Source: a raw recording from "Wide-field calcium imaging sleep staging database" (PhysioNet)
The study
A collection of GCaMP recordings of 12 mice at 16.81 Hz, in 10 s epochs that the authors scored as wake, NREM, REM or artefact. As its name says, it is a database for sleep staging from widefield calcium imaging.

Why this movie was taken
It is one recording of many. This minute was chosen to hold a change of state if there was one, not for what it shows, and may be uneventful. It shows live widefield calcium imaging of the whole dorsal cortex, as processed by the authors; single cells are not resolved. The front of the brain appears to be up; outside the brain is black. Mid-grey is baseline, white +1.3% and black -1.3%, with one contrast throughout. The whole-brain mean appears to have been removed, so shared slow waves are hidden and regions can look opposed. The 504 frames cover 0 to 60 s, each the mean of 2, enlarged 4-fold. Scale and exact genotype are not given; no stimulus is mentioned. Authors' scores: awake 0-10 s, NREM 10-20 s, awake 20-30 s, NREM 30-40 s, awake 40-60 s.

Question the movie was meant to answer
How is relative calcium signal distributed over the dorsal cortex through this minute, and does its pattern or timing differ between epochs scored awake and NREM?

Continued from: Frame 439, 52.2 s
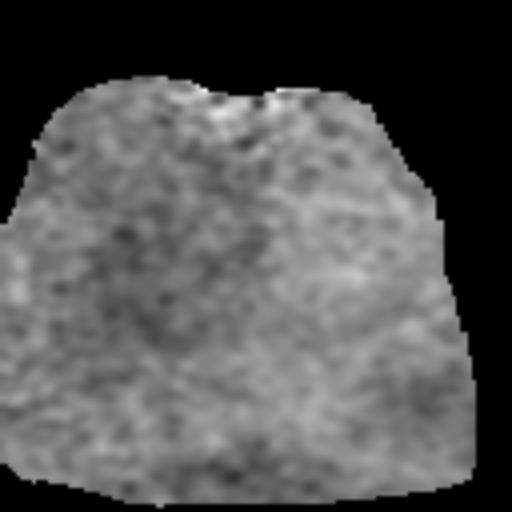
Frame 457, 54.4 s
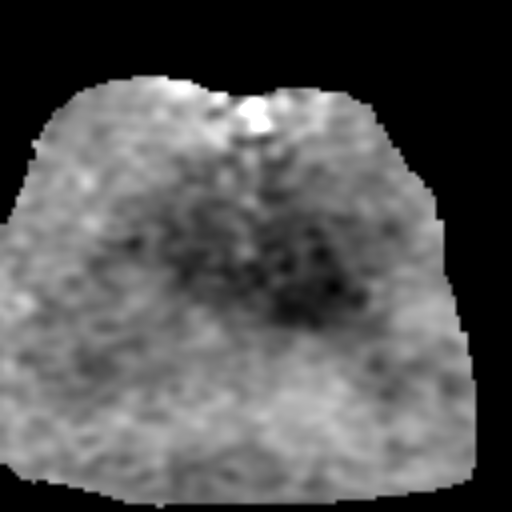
Motor cortex ends its one-sided lull, and sensorimotor cortex of both hemispheres then falls together into a deep trough. The first hemisphere's low zone gathers toward the midline at 52.5 s and stops sharply there while the opposite side is still raised. By 53.0 s it has almost gone. From 53.2 s new lows appear in the sensorimotor cortex of both hemispheres, forming an oblique band by 53.4 s, and the two sides deepen together by about 53.6 s. The second side then goes deeper, and motor cortex in front loses its rise. After a slight easing at 54.0 s, the second side is deepest at 54.3-54.4 s, near the 39.1 s site.

The near-simultaneous fall suits fast callosal coupling or a shared thalamic withdrawal of drive, and not a lull passing from one hemisphere to the other. The earlier motor lull may have been relayed backward to sensorimotor cortex, or may be a separate event. The sequence resembles that near 30.4 s, scored NREM, yet this epoch is scored awake, so it does not distinguish the states either.

Parietal and medial visual cortex rises as the trough forms, perhaps partly through mean removal. The frontal midline flare at 54.4 s still looks vascular or motion-related.

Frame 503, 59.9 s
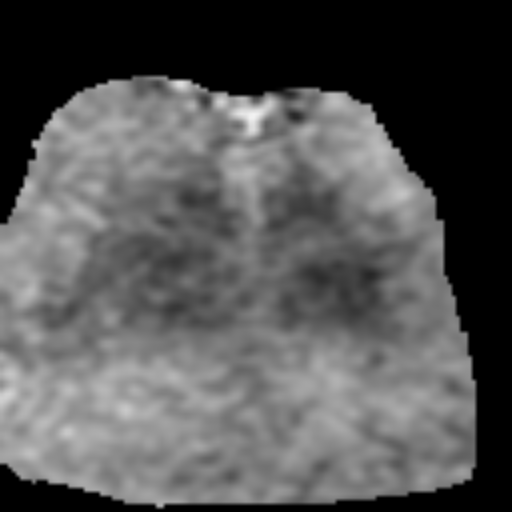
Sensorimotor cortex holds, releases and re-enters its relative lull to the end of the minute, still scored awake. The deep trough lasts until about 55.7 s, with parietal and medial visual cortex raised behind it on both sides. By 56.1 s it is shallower and the low zone also covers medial motor cortex of both hemispheres. By 57.1 s motor cortex has recovered and the lull is back in sensorimotor cortex, mainly in the second hemisphere. It becomes mild, broad and two-sided at 58.1 s, nearly vanishes at 58.7-58.9 s and returns by 59.9 s.

The return to the second hemisphere's site suggests that its neurons repeatedly lose thalamocortical or callosal drive, while the forward excursion could be spread or a separate motor lull. These swings take 2-3 s, much like those in the second NREM-scored epoch. The pale midline between the paired lows may be vascular or motion-related.

Across this minute, similar lulls recur under both scores, so relative pattern alone does not separate awake from NREM; mean removal may hide shared slow waves that would.

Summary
Cortical neurons exchange excitation within areas, across the callosum and with thalamus; GCaMP reports their pooled calcium relative to the brain-wide mean. In this minute two patterns kept recurring. One is a two-sided relative lull in medial sensorimotor cortex, at 0.6-1.8, 7.8-9.8, 19.1 and 24.8-28 s, through most of 31-40 s (deepest, -1.2%, near 39.1 s), at 43.4 s and at 53.6-58 s, returning at 59.9 s. The other is a frontolateral activation with posterior cortex low, near 4.4, 12.7-13.9, 45.7-46.9 and 49-50 s. A one-sided sensorimotor burst came at 4.8-6.3 s. Sharp, abrupt signs of brain motion appeared at 10.5, 43.7 and 47.6 s; the first two preceded frontolateral activation by about 2 s and darkening of the posterior venous edge by about 3 s. Changing thalamocortical and callosal drive, with movement or arousal, probably underlies these swings. Midline and edge signals were probably vascular or motion-related.

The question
The movie answers this partly. It shows the distribution: medial sensorimotor cortex often falls below the mean while frontal, lateral or posterior cortex rises, with varying hemispheric balance. It shows no consistent awake-NREM difference. The two NREM epochs are the extremes: the sensorimotor sites average below -0.4% for 6% of 10-20 s and 86% of 30-40 s, against 19-45% of the awake epochs. Both patterns occur under both scores, and no boundary brought an abrupt switch. The first NREM epoch also contains apparent movement at 10.5 s, so it may include a brief arousal. In three other recordings of this mouse the lull took 0-21% of NREM, 0-33% of awake and 8-64% of REM epochs, again overlapping. There are only two NREM epochs here, and mean removal would hide shared slow waves, so a real difference remains possible.

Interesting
1. One sensorimotor site swings both ways: the burst at 5.5 s and the troughs at 8.7, 19.1, 27.3, 32, 37, 39.1, 43.6, 54.3 and 59.9 s share nearly the same centre. This could mark a limb area that is driven during movement and loses drive when the animal is still. The shared site is secure, the cause uncertain. Restore the mean, correct for blood, and record spiking there with EEG, EMG and limb video.

2. Matching sensorimotor areas rise and fall with no measurable delay (correlation 0.82), while medial motor cortex leads sensorimotor cortex by about 1 s on both sides. A lead of varying length appears in the three other recordings. Callosal coupling is one candidate for the first: between awake barrel cortices, silencing callosal terminals reduces such correlation (PMC8253780). The second could be slow front-to-back relay or successive thalamic inputs. Confidence is moderate. Measure lags over many events in each state, then silence callosal or motor axons.

3. Apparent movement, frontolateral activation and then posterior venous darkening follow in the same order once under NREM and once under awake scoring. Another recording of this mouse contains the same motion signature, also under both scores, each time followed by frontolateral activation. In other mice, fidgets drive much of awake neural and blood signal (PMC7758068), and microarousals in NREM constrict arterioles (PMC9941497). Brief arousals could therefore blur 10 s scores. The order is fairly secure, the arousal is inferred. Add EMG and video and rescore at finer time steps.

